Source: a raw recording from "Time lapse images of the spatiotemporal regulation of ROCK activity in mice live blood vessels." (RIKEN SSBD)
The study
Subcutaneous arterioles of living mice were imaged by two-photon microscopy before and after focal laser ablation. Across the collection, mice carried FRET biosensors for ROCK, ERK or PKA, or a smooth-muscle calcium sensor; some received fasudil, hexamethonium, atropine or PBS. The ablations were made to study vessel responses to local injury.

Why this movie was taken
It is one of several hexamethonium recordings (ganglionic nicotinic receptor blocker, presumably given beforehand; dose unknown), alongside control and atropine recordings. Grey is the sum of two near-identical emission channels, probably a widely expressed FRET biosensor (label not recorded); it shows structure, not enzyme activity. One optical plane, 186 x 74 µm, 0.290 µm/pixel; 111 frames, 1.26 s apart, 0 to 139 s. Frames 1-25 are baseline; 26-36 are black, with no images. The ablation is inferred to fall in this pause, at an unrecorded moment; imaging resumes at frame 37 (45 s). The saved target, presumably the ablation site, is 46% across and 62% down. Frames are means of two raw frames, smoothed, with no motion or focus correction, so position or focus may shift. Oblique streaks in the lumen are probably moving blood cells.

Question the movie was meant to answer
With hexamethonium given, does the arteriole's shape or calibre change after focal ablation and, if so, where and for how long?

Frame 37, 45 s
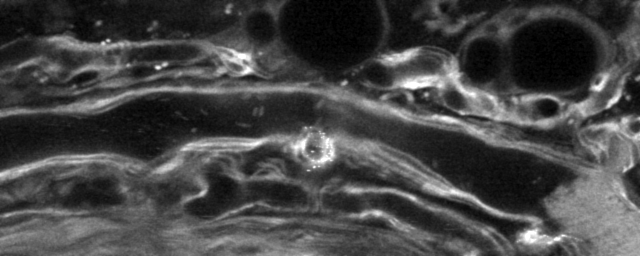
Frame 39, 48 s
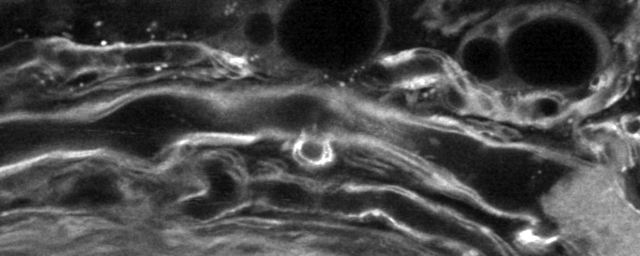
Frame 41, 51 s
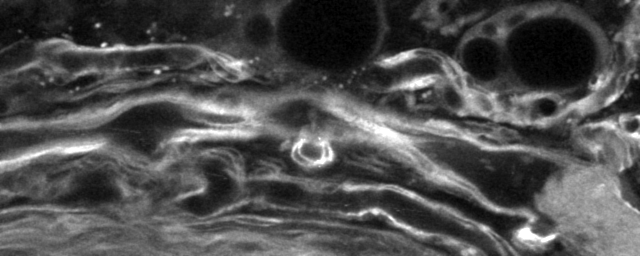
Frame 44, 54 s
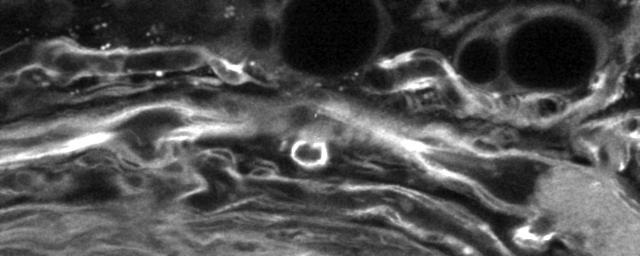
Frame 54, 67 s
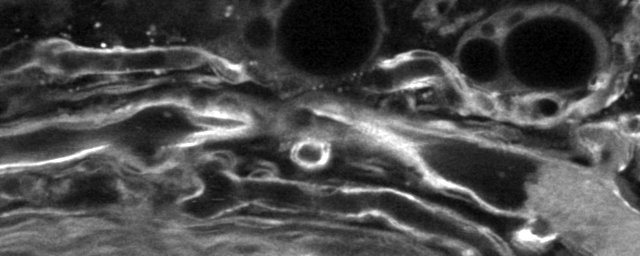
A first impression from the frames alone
Injury constriction has a brief distant part and a lasting local part under presumed ganglionic block. Seen: the segment 60-85 µm away narrows to 3-4 µm or closes by 52-54 s, then reopens from its outer end between about 55 and 75 s. About 40-50 µm around the lesion is still largely closed at 139 s. Known: constriction can be conducted along arteriolar walls through connexins. Inference: distant muscle may follow a short electrical signal while near muscle has persistent calcium entry, mediators or ROCK-supported tone. The split could define separate mechanisms within one response. Lost flow and pressure are an alternative for the distant part.

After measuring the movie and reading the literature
Injured arteriole reopens far away, not near
In all three drug-treated recordings examined, a small artery clamped along much of its visible length after a laser injury and later widened again on at least one side while a stretch at or beside the wound stayed largely shut; whether muscle, clot or lost blood pressure keeps it shut cannot be told from these images.

The cause cannot be tested here: no movie opened reports calcium, voltage, ROCK activity or blood pressure, and the start of closure is hidden in the recording pause.

What is seen: after the laser wound, tissue 48-80 µm to the left narrows from about 18.5 µm to 1-4 µm at 52-57 s, then recovers to 66-82% of its starting width. About 50 µm around the wound, shifted to the right, is still at 0-36% at 139 s. The first reader saw this correctly, in one vessel.

Three details change its meaning. On the left, recovery does not run from the outer end: half-recovery is 66-72 s at every position from -80 to -16 µm. What varies is how much is regained, falling from 82% to 34% towards the wound, apart from a pocket that never closed. And the shut core is not just a filled tube: at +23 and +31 µm its outer walls remain drawn together, which favours continuing contraction, although granular material, probably platelets, gathers late.

Some measurements oppose a simple single relaxation. In 7c and 4b, tissue beside the wound recovers about 10-20 s later than tissue farther left; the right side of the main movie shows a weak outside-in order; and the far right of 7c regains only 33-54% in places.

The vessel was not fresh. A lesion-like scar about 80 µm to the right carried a mass that grew from 159 to 620 µm² before the new ablation and appears to have blocked the lumen until about 77 s. The right side cannot be read as a response to one wound.

A lasting narrow zone with a reopened flank occurs in 3 of 3 hexamethonium movies opened. It is absent in 2 of 3 others: in control 190209 the wound reopened with the rest at 59-64 s, and in the atropine movie everything reopened at about 103-111 s as blood cells returned. The remaining control cannot be measured, but its wound zone reopened after one flank, which weakens any drug contrast. Hexamethonium recordings also share one date.

The sweeping openings, and the overshoot of the 4b flank, suggest that returning pressure sets part of the timing. Two separate mechanisms remain possible, not shown.

Averaging and smoothing could not create the change; partial loss of the lumen from the single plane is not excluded. The nearest paper opened reports widespread constriction after damaging laser power in brain arterioles; the position-by-position recovery is what is left as new. The source paper was not found.

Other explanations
1. Passive reopening as pressure or flow returns, about 30% as the main cause of flank timing. FOR: atropine 3c opens along the visible length at about 103-111 s as blood cells reappear; the 7c left flank opens at about 67-68 s along some 30 µm; control 190209 opens from right to left, 59 to 64 s, through the wound; the 4b left flank overshoots baseline. AGAINST: main-movie recovery is slower, happens while the wound is shut and precedes clearing of the right-hand mass at about 77 s. Flow direction unresolved.
2. First reader's two mechanisms (brief conducted electrical signal, separate sustained local tone), about 15%. Later recovery beside the wound in 7c and 4b is compatible; the graded amplitude and common timing in the main movie do not require it. Gap-junction block, calcium and voltage tests cannot be run here.
3. Lumen leaving the plane, about 5% for the flanks. Neighbours stay recognisable and walls approach from both sides; no volume data.
Contributing factors, not exclusive: the second lesion and its thrombus confound the right-hand side of the main movie; clot alone is an unlikely cause of the shut core at +23 and +31 µm (drawn-in outer walls) but possible late in 4b and in 7c.

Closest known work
Nearest opened paper: PMC9481242, two-photon optogenetic constriction of mouse brain arterioles. Same: excessive laser power damages the wall and gives widespread constriction, even in a control mouse, while ordinary stimulation spreads little. Differs: brain, not skin; the passages read give no near-versus-far recovery map, hexamethonium or thrombus. Left as new: only the position-by-position recovery measured here.
PMC5975571 (opened): electrical vasoconstriction of rat saphenous artery recovers quickly (about 30 s, neural) or slowly (about 10 min, non-neural). Differs: separated by stimulus type, not distance from a wound.
PMC7431600 (abstract only): conducted constriction in mouse afferent arterioles depends on connexins. No injury.
PMC6221078 (abstract only): conduction during extended local stimulation in rat mesenteric arteries in vitro.
PMC7383902 (opened): biosensor imaging review; no arteriole spasm passage found.

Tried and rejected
Onset speed with distance: hidden in the pause. Streak-angle estimate of flow direction: too few streaks, inconsistent angles. Automatic widths within about 10 µm of the ablation ring are unreliable (ring and dark gaps outside the vessel); raw space-time plots were used there. Late widths at +40 to +64 µm are broken up by cells or platelets in the lumen. Control 190429_2a was not measured because tissue and plane shift. First control script failed, rerun in a check. Atropine 3c was judged from the kymograph picture and one flank's printed widths, its bin table being cut off in the output. Fasudil and calcium movies were not among those offered.

